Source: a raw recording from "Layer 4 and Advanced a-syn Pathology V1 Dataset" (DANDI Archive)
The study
Alpha-synuclein preformed fibrils, which seed Lewy-like aggregates, were injected into mouse primary visual cortex (V1). Neuronal calcium was imaged there in living mice, in layer 4 at 3-6 months and in another line at an advanced stage.

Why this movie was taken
It is one of many runs collected to follow V1 activity; nobody chose it for its content. It is a spontaneous run (spont03) from Scnn1a-Cre:GCaMP8s mouse 1149, 6 months after injection; fibrils or control is not stated. Two-photon imaging shows GCaMP8s, mainly in layer 4 excitatory neurons; it brightens when they fire and does not label aggregates. Left: fluorescence, fixed contrast. Right: same field, dF/F above each pixel's 30th percentile in this clip, black 0% to white +134%; fine speckle is noise, embossed edges are motion. The clip is raw frames 673-1272 of 3000, recorded at 10 Hz; four are averaged per frame (0.4 s), so faster events are blurred. It has 150 frames, 0-59.6 s on the clip's clock. Frames were rigidly aligned (up to 4 px), shrunk and smoothed; bleaching is uncorrected. Scale is not recorded; the view may be rotated or mirrored.

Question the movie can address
Without a programmed visual stimulus, which cells change in brightness, when, and how are the changes distributed in space and time?

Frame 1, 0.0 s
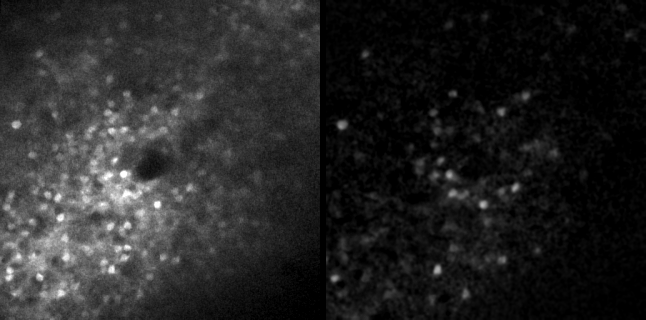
Layer 4 excitatory neurons of V1 are the main input station for visual signals relayed by the thalamus. They excite one another and layer 2/3, while local inhibitory cells, unlabelled here, keep their firing sparse. Each spike opens voltage-gated calcium channels, and GCaMP8s in the cytoplasm brightens as it binds the calcium, then dims over several hundred milliseconds as pumps and buffers clear it. With no programmed stimulus, the run probes activity that the circuit generates itself or that follows arousal and movement. Alpha-synuclein aggregates could alter such activity, but they are unlabelled and this mouse's treatment is unstated.

The labelled somata crowd one side of the field within a haze of dendrites and axons, and the dark oval beside the densest group is probably a blood vessel, which contains no indicator. The network is already sparsely active: perhaps two dozen somata stand above their own baselines, several near the vessel and others isolated, while most cells and the neuropil stay near baseline. Many somata bright in raw fluorescence show little dF/F, so their brightness probably reflects high indicator content or steady calcium rather than a current burst. One frame cannot tell whether the active cells are just starting to fire or decaying from earlier spikes.

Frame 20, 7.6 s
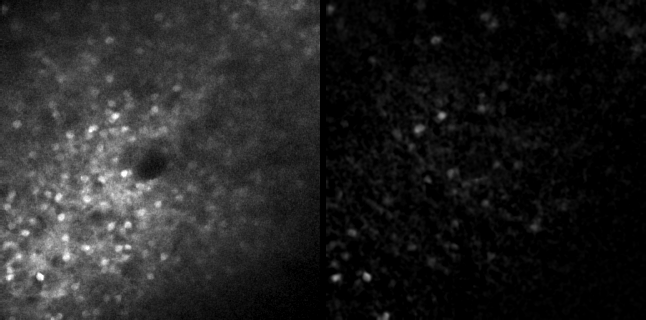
Activity passes from one small set of layer 4 neurons to another rather than recruiting the whole population. The group beside the vessel and the isolated soma at the margin stay above baseline through 2.4 s, and one member of the group brightens by 0.8 s and holds to 1.6 s. Most have faded by 4.0 s. That outlasts the GCaMP8s decay after a single spike, so these cells probably kept firing for a second or two.

From 3.2 s a compact cluster farther from the vessel has become active. One of its cells switches on abruptly and then holds a nearly level signal to 7.6 s, while its neighbours dim and another soma nearby brightens late. Nearby cells may share input, but their differing time courses argue against a single synchronous burst, and no travelling wave appears. The field-wide dip near 2.4 s, roughly 10%, reaches sparsely labelled tissue as strongly as dense, so it is probably slight focus or signal drift rather than neuropil quieting.

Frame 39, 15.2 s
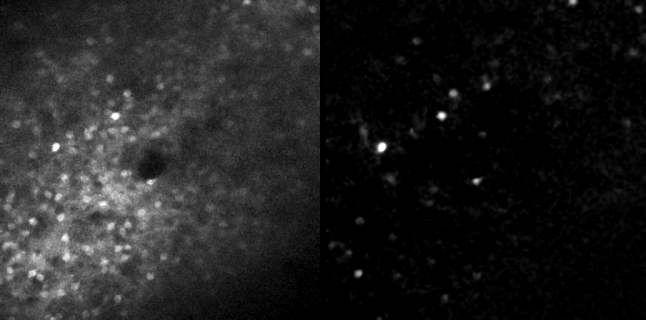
Individual layer 4 neurons take turns firing, and one of them returns to activity within seconds. Of two neighbouring somata already active at 7.6 s, one climbs to a peak near 10.0 s and fades from about 11.6 s, so it probably fired a sustained burst. The other dims meanwhile, then rebounds at 13.2 s. Shared input alone does not explain such opposite timing; each cell's own synaptic drive and local inhibition probably matter too.

At 13.2 s a scattered set begins to rise almost together: the re-activated cell, a soma at the vessel's edge and, more weakly, two others. One of these weak starters climbs for over a second, then steps up at 14.8 s to become the strongest cell by 15.2 s, which suggests gathering drive followed by a burst of spikes. Another soma near the re-activated cell also brightens, with quiet tissue between them, so the recruitment is partly synchronous but sparse.

The apparent lull at 12.0-12.8 s is not a pause in firing: the whole field loses up to 20% of its signal, while a margin soma keeps gaining relative to its surroundings. The background pattern also drifts between 12 and 16 s, so a focus shift may contribute to the new set, least certainly at the vessel's edge.

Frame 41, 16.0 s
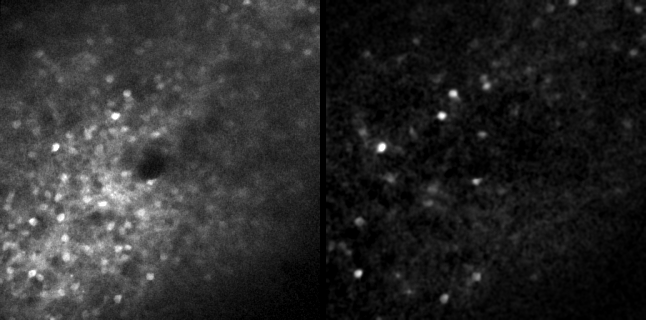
The scattered layer 4 ensemble stays active and gains members rather than switching off. The strongest soma remains bright through 16.0 s, so it probably kept firing after its initial burst, although residual calcium contributes over so short a time. Of the two active cells near each other, one dims slightly while its neighbour brightens, so their firing remains only loosely coupled. Far across the labelled group, two more somata climb stepwise through 15.6 s and 16.0 s. They begin rising while the surrounding tissue is still dark, which favours their own spiking over a general brightening.

A diffuse increase then spreads over much of the field at 16.0 s. Dendrites and axons carrying weak, widespread input could produce it, perhaps with an arousal change. However, it extends into sparsely labelled tissue, as the earlier dips did, so recovery of focus or overall signal is equally plausible. It appears almost everywhere at once, with no travelling front.

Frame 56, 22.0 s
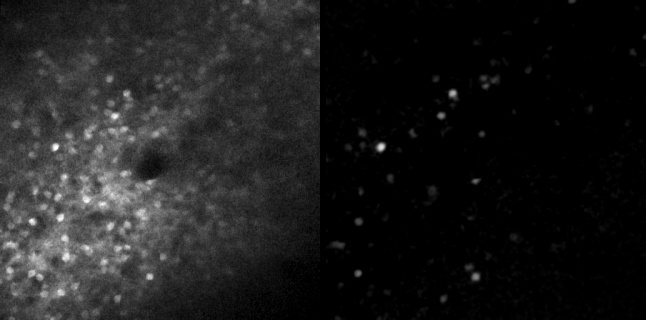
The layer 4 ensemble now shows sustained activity instead of brief turns. The strongest soma holds a plateau for about six seconds, and its slight dimming at 22.0 s is no more than the loss across the whole field. GCaMP8s would have dimmed sooner after one burst, so this cell probably kept firing, though slow calcium clearance could also prolong the signal.

Its companions follow their own courses. Of the neighbouring pair, one loses about a third of its signal by 19.2 s and partly recovers at 21.6 s, while the other stays bright throughout. A small cluster beyond them gains visible members by 20.0-20.8 s, and a soma across the labelled group dims at 16.8 s, then climbs to exceed its earlier level by 20.8 s. Such divergence supports cell-specific drive. The fine background pattern is nearly constant meanwhile, so no progressive tissue drift shapes these courses, although the whole plane may have settled at a slightly different depth from before.

The diffuse signal drops by 18.0 s, returns by 20.8 s and falls again at 22.0 s, sparsely labelled tissue included. This weakens the neuropil or arousal reading of such rises, and the final dimming is probably not reduced firing.

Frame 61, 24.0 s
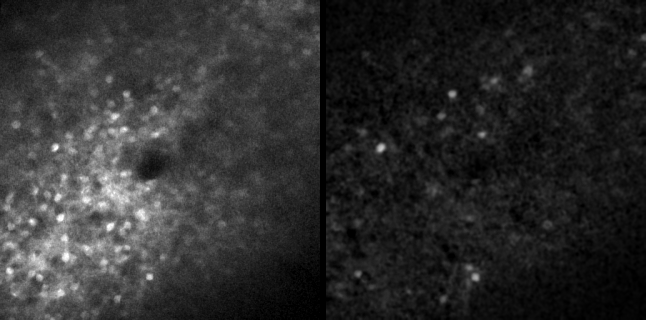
The sustained layer 4 ensemble is turning over: some members wind down while others take up firing. The strongest soma recovers at 23.2 s, then loses about a quarter of its dF/F by 24.0 s although its surroundings brighten, so it is still active but its firing has probably eased. The neighbouring pair beyond it dims, as do two somata in the dense group. These cells fade while the surrounding signal rises, so a field-wide signal loss cannot explain their decline, and their firing has probably slowed.

Meanwhile, a soma near the vessel strengthens from 22.8 s and a more distant one brightens by 24.0 s. Both stand out from their surroundings, which favours new spiking, though part of their gain comes from the general rise.

That diffuse rise begins at 22.8 s and covers the field by 24.0 s, as large in sparsely labelled tissue as in dense. Activity in labelled neuropil should be strongest where labelling is dense, so a focus or signal change remains the likelier cause; a focus shift could also dim some somata.

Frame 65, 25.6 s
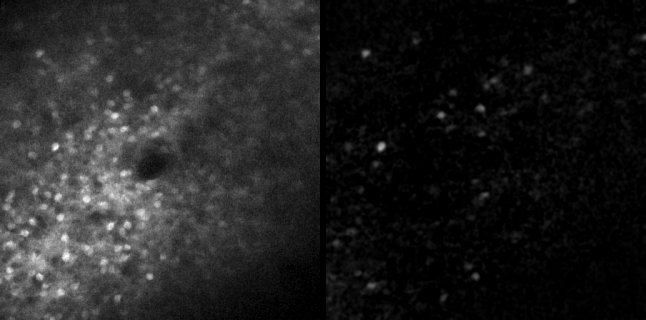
The layer 4 ensemble keeps its most persistent member while several others change places. The strongest soma brightens again at 24.4-24.8 s and stays bright at 25.6 s, about eleven seconds after its steep rise, so it probably keeps receiving drive rather than clearing calcium from one burst. A soma just beyond the vessel climbs to a peak near 24.8 s, then weakens, consistent with a brief burst.

By 25.6 s an isolated soma far from the dense group stands out sharply and another brightens nearer the vessel, while the vessel-side soma that had strengthened at 22.8 s and one other fade. The two gains occur against falling surroundings, which favours new spiking. However, gains and losses coincide in one 0.4 s step and the vessel outline shifts, so cells moving in and out of focus could contribute.

The diffuse signal is lost across densely and sparsely labelled tissue alike, again arguing against neuropil silencing as the main cause.

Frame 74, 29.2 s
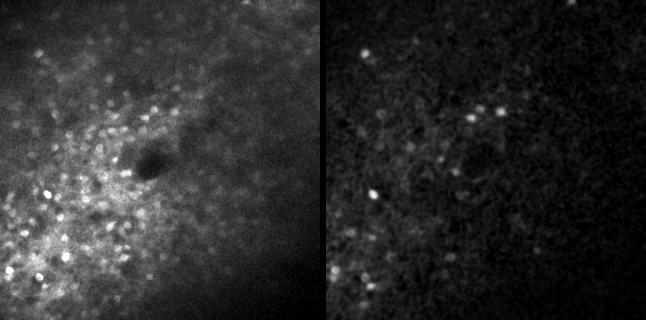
A scattered group of layer 4 neurons is recruited almost together as the longest-running member fades. That cell, still bright at 25.6 s, dims gradually through 27.2 s and keeps only about a third of its signal at 28.0 s while its surroundings brighten. The decline takes over two seconds, slower than GCaMP8s decay, so its spiking probably tapered off rather than stopping at once.

Between 27.2 and 28.0 s, a soma in the dense group goes from near baseline to one of the strongest signals, and it leads the field from 28.4 s. Somata beside and beyond the vessel and at the field margin rise in the same window. Such steep, near-synchronous gains at separate sites suggest spike bursts driven by shared input, from thalamus or cortex, but the trigger is not visible. The background pattern between active cells also changes faster than usual at 26.4-27.2 s, so a small focus shift could exaggerate the exchange. The cells then diverge: the dense-group soma stays bright to 29.2 s, the vessel-side one fades, and of two near neighbours beyond the vessel, one weakens while the other holds.

The diffuse rises at 28.0 and 29.2 s favour densely labelled tissue, so neuropil activity is more plausible here than in earlier swings, though focus changes could still contribute.

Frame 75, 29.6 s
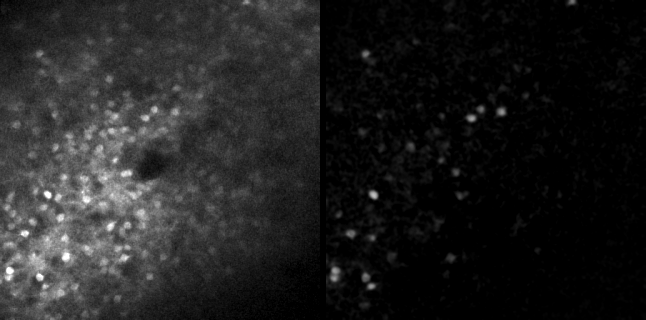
The recruited layer 4 neurons stay active while the weak signal between them collapses. Within 0.4 s the diffuse signal falls to baseline or below across most of the field, yet the strongest soma in the dense group dims only slightly more than its surroundings and the neighbours beyond the vessel hold most of their signal. Residual calcium alone could carry these somata over so short a step, so continued spiking is not proven.

A few cells depart from this general loss. Of two touching somata at the field margin, the one that switched on at 29.2 s keeps its signal and now matches its dimming partner, and a soma nearby in the dense group also holds nearly steady; holding level while the whole field loses signal favours fresh spikes. The isolated soma far from the dense group dims more than most, so its firing has probably slowed.

The drop reaches sparsely labelled tissue too, which weakens the neuropil reading I favoured for 28.0-29.2 s. A focus or signal change probably contributes, although quieting of dendrites and axons could add to it.

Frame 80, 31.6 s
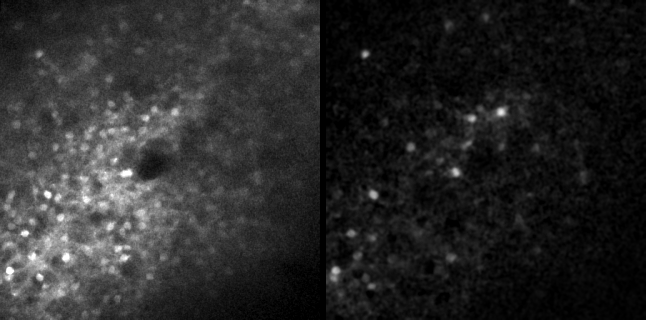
The active layer 4 ensemble shifts toward the vessel as several neurons recruited near 28 s decline. The vessel-side soma, faint at 30.4 s, brightens at 30.8 s while most of the field is still near baseline, then becomes one of the strongest by 31.6 s. Its early, stepwise rise favours renewed spiking over a general signal recovery. A neighbour beyond the vessel peaks at 31.6 s, while its companion changes less, so even close cells probably receive different net drive.

The previously strongest dense-group soma dims through 31.2 s, then recovers partly. One of the touching margin cells sinks lowest near 30.8 s and regains only part of its signal by 31.6 s despite the rising background, so its firing has probably slowed without stopping.

The diffuse signal nearly vanishes at 30.4 s and returns from 30.8 s, including around the vessel and across sparsely labelled tissue. Neuropil near the vessel may be active, but the vessel looks slightly different too, so tissue movement or a focus change could explain much of this, including part of the isolated distant soma's dip and recovery.

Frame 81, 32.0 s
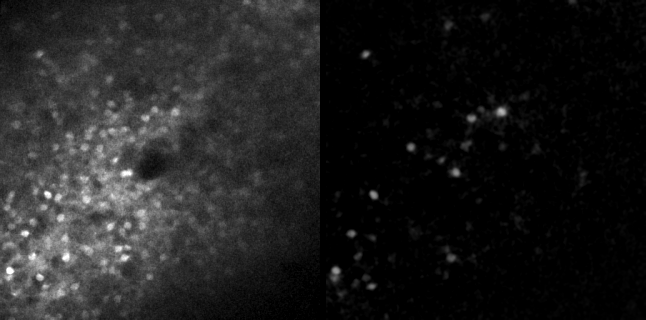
The same sparse layer 4 ensemble stays active, with one member still being recruited, while the weak signal between its members collapses again. The soma beyond the vessel remains the strongest. The cell between the vessel and the distant margin keeps its dF/F level while the whole field loses about 14% of its signal, so its own calcium is probably still rising, which favours fresh spikes. For the others, residual calcium alone could bridge one 0.4 s step.

The vessel-side soma that led the 30.8-31.6 s rise, the isolated distant soma and the touching margin cells all look dimmer. Nearly all of this matches the general drop, so it is little evidence that their firing eased. A weaker soma in the dense group nearly disappears, a slightly better candidate for slowed firing.

The diffuse loss reaches dense and sparse labelling alike within one step. It therefore resembles the 29.6 s drop and favours a focus or signal change over neuropil quieting, making the preceding diffuse rise a weak sign of activity.

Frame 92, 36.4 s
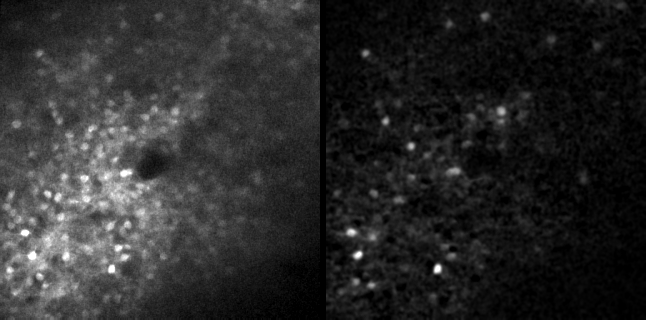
Layer 4 activity moves away from the vessel into the dense group near the field margin, as some established members wind down and others take up firing. One dense-group soma, nearly at baseline at 32.8 s, brightens by 33.6 s and becomes the strongest by 35.6 s, while a close neighbour climbs by 34.4 s and stays bright. A third, farther along the group, appears faintly at 34.8 s and surges by 36.4 s. The first two stay bright, and the third starts to rise, while the diffuse signal is low, so renewed spiking is likely. Their staggered onsets suggest separately timed drive rather than one shared burst.

The dense-group soma recruited near 28 s fades from 34.8 s, as does one of the cells beyond the vessel, while its companion there stays active. The fading cells dim even as the background rises, so their firing has probably slowed. One touching margin cell also stays weak, supporting its earlier decline.

The diffuse signal rises at 33.6 s, vanishes, then returns from 35.6 s. By 36.4 s embossed edges reveal tissue movement, so small changes are uncertain; an accompanying arousal change is possible but unmeasured. The vessel-side signal, now stretched with two peaks, is probably two touching cells, the newer one just starting to brighten.

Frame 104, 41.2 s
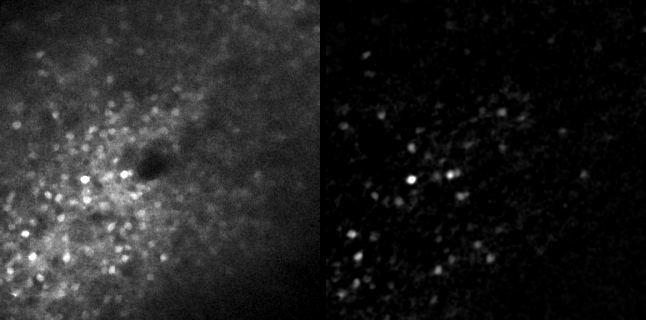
Layer 4 activity swings back toward the vessel as a new soma takes over as the most active cell, part of a near-synchronous gain in about ten scattered cells between 36.0 and 37.2 s. This neuron, lying between the dense group and the vessel, is weakly above baseline at 36.4 s, among the strongest by 37.2 s, and still the brightest at 41.2 s. Such a fast rise and four-second plateau suggest a burst followed by continued spiking. One of the touching vessel-side cells joins by 37.6-38.0 s and also stays bright, while its partner remains dimmer. The cell that surged at 36.4 s loses about a quarter of its signal by 37.2 s, then declines only slowly to 41.2 s, so its initial burst was probably followed by further spiking.

A third soma near the new leader, already active, brightens further at 37.2 s, weakens, and recovers at 39.6 s, so these neighbours share onsets only partly. Weaker cells below the vessel and in the dense group emerge by 39.6-40.4 s.

At 41.2 s most signals and the background fall together, so reduced firing is uncertain.

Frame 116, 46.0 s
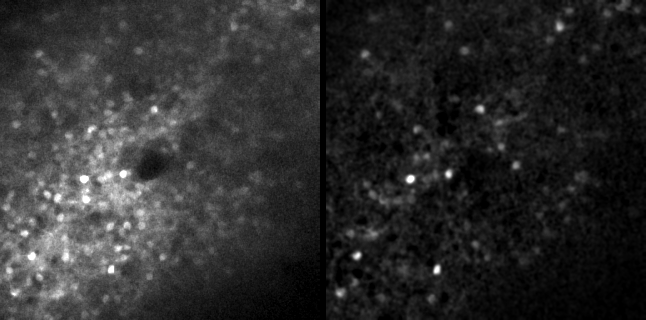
The leading layer 4 neuron weakens and fires again while other cells take their own turns. This soma, between the dense group and the vessel, dims from 42.4 s to a low near 44.4 s, when it keeps about half its signal, then regains its strength by 45.2 s. The low persists after the background has begun to recover, so it probably reflects a real slowing, and the steep rebound a fresh burst. The vessel-side soma recovers earlier, by 44.4 s, while its touching partner fades, so even cells in contact are driven separately.

In the dense group, one soma strengthens by 41.6-42.0 s and stays strong at 43.6 s while the surroundings are dark, which favours sustained spiking. Another stays at a moderate level until 44.0 s, surges by 44.4 s and remains bright. These offset onsets argue against one shared burst.

A soma beyond the vessel climbs stepwise from 44.8 s and is bright by 45.6 s, before the surrounding signal rises, so it has probably begun spiking. An isolated one in sparsely labelled tissue more than doubles in the last step to 46.0 s. That gain is less certain, because streaked edges suggest tissue movement and the diffuse rise again spans sparse labelling.

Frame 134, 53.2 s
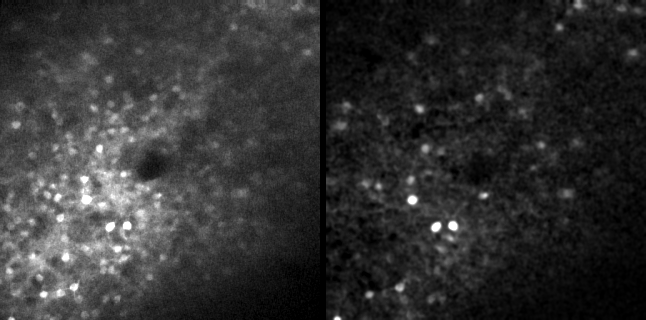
Layer 4 activity drains from the 46.0 s ensemble, then concentrates in three nearby neurons deeper in the dense group. The former leader dims from about 47.2-48.0 s and is weak by 50.8 s. A dense-group soma stays strong to 48.4 s, then fades by 50.8 s, so both cells have probably slowed or stopped firing. Meanwhile, a soma at the field margin rises by 48.4 s and declines slowly, and another near the vessel takes its turn at 49.2-50.8 s.

Two of the three fire twice. They brighten together at 49.2-49.6 s, sink by 50.8 s, then surge again from 51.6 s to the white limit by 52.0 s while the diffuse signal is falling, which strongly favours spike bursts. The third, beside one of them, is barely active at 52.0 s but reaches the same level by 52.8 s. Shared input or recurrent excitation could recruit them in this staggered order, but the movie cannot separate these.

The soma beyond the vessel and the isolated one remain active at 47.2 s, which makes their earlier gains more likely to be real spiking. The diffuse rise at 53.2 s again remains ambiguous.

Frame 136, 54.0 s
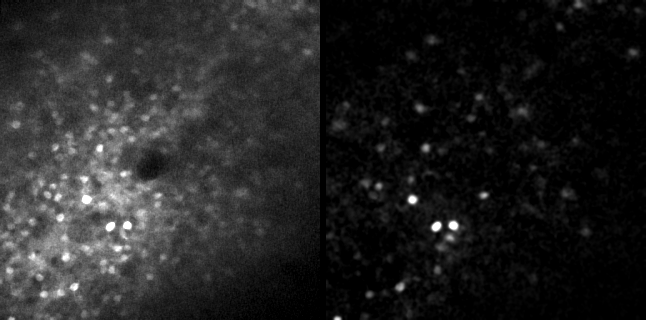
The three dense-group neurons keep dominating layer 4 activity while the weak signal around them collapses. Two have now stayed strong since 52.0 s and the third since 52.8 s, and none visibly dims by 54.0 s. For the first two this outlasts what one spike would usually produce, so repeated spiking is probable. All three are at the white limit of the dF/F scale, however, so modest gains or losses would be hidden.

A soma touching the close pair, already rising at 53.2 s, strengthens at 53.6 s and remains distinct at 54.0 s, and a fainter one farther on appears over the same steps. Because both persist as their surroundings darken, weak new spiking is likely, perhaps through input shared with the pair, although signal spilling from such bright neighbours could contribute to the closest.

The diffuse signal holds at 53.6 s, then falls across dense and sparse labelling alike. The rise at 53.2 s therefore repeats the earlier field-wide swings and is weak evidence for neuropil activity.

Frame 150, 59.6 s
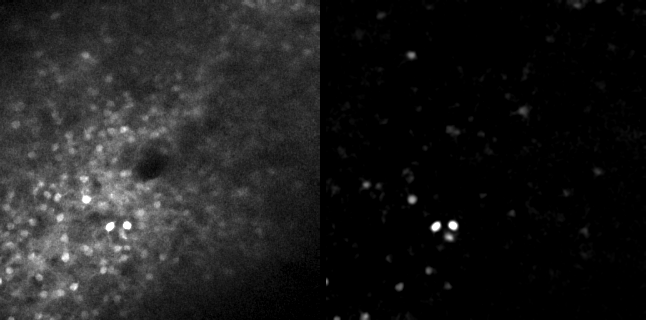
Layer 4 activity narrows to the close pair of dense-group neurons as most other active cells fade. The pair stays at the white limit through 59.6 s, more than six seconds after both became strong, so repeated spiking remains the likeliest reading. Slow calcium clearance could prolong the signal, and with treatment unstated, nothing here ties it to pathology. The third neuron holds to about 57.2 s once the field-wide dips are allowed for, then declines in steps to 59.6 s, when it is still clearly active. Its decline over two seconds suggests slowing spiking while calcium is cleared.

The soma touching the pair persists, whereas the fainter one beyond it is lost by 56.8-57.2 s. Cells near the vessel also fade, yet an isolated soma in sparsely labelled tissue strengthens late and another in the dense group emerges by 58.8 s, both against dark surroundings, favouring new spiking.

The diffuse signal rises at 56.0 s, vanishes, and partly returns at 57.6 s, again a weak sign of neuropil activity. Across the minute, activity has mostly moved between small, changing sets of cells, without a visible travelling wave.

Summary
Layer 4 excitatory neurons of V1 receive thalamic and cortical input, and local inhibition keeps their firing sparse. GCaMP8s reports each cell's spiking as a calcium rise that outlasts the spikes. Over this minute, activity moved between small, changing sets of neurons rather than recruiting the whole population.

Cells around the vessel were active at 0-2.4 s and faded by 4.0 s. A scattered ensemble then formed from about 13 s, led by one soma that rose from 13.2 s and stayed bright from 14.8 to about 26 s. As it faded, several separate cells rose almost together at 27.2-28.0 s. Firing moved into the dense group by 35.6 s, then toward the vessel from 37.2 s, where a new leader weakened near 44.4 s and fired again. From 52.0 s, three dense-group neurons dominated, and a close pair stayed at the top of the scale to 59.6 s. Repeated spiking probably sustained the longest signals. Field-wide swings from about -20% to +13% also occurred. They scaled almost alike in dense and sparse tissue and even inside the vessel, so they probably owe more to focus or signal changes than to neuropil.

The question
The movie answers this partly. It shows clearly that individual somata change at different times: compare 22.0, 29.6, 41.2 and 59.6 s, where different cells lead. Active cells are scattered through the labelled region, sometimes as close neighbours, with partly shared onsets (13.2, 28.0, 37.2 and 52.0-53.2 s) and no visible travelling wave. Individual episodes last from under a second to about seventeen seconds.

It does not establish spike counts, synchrony finer than 0.4 s, or the cause of any onset. Focus changes make diffuse signals and some somatic gains uncertain: the background between the active cells also changes slowly and holds one distinct pattern at about 15-22 s. Shifts of a few micrometres usually alter somata only modestly (PMC7318612), so focus alone is unlikely to explain the largest steps, but depth was not measured. Pixel baselines come from this clip alone. Nothing here separates fibril from control activity.

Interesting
1. Some activity may return. The isolated soma in sparse tissue and one beyond the vessel are active at 0.0 and 29.6 s, and again at 41.2 s, the isolated one weakly, but are near baseline at 22.0 and 59.6 s. The vessel-side signals at 0.0 and 29.6 s come from two different touching cells. Across the hundred most variable cells, the pattern at 41.2 s resembles the start (correlation 0.36) more than time-shifted data would, but at 29.6 s (0.15) it does not. Confidence is low, because the background away from the strongest cells also resembles the start more at those two times, so the focal plane may have returned. Test with volumetric imaging, a static red marker and correlations against shuffled data across all 3000 frames.

2. A close pair stays strongly active from 52.8 to 59.6 s. Shared input, recurrent excitation, weak inhibition or slow calcium clearance could explain this. The persistence is clear; its cause is not. In somatosensory layer 2/3, fibril seeding from the striatum raised spontaneous activity and synchrony (PMC8643497), but long episodes also occur in another mouse's run here, whose treatment is equally unstated. Test with targeted recordings during imaging, then compare known fibril and control mice with aggregates labelled.

3. Several separate somata rise within 27.2-28.0 s as the previous leader fades, and about ten gain between 36.0 and 37.2 s. A shared drive, perhaps arousal or movement, could cause such switches. Confidence is low, because the background pattern changes just before the first and edges show movement near the second. Test against pupil, running and motion traces over many runs.

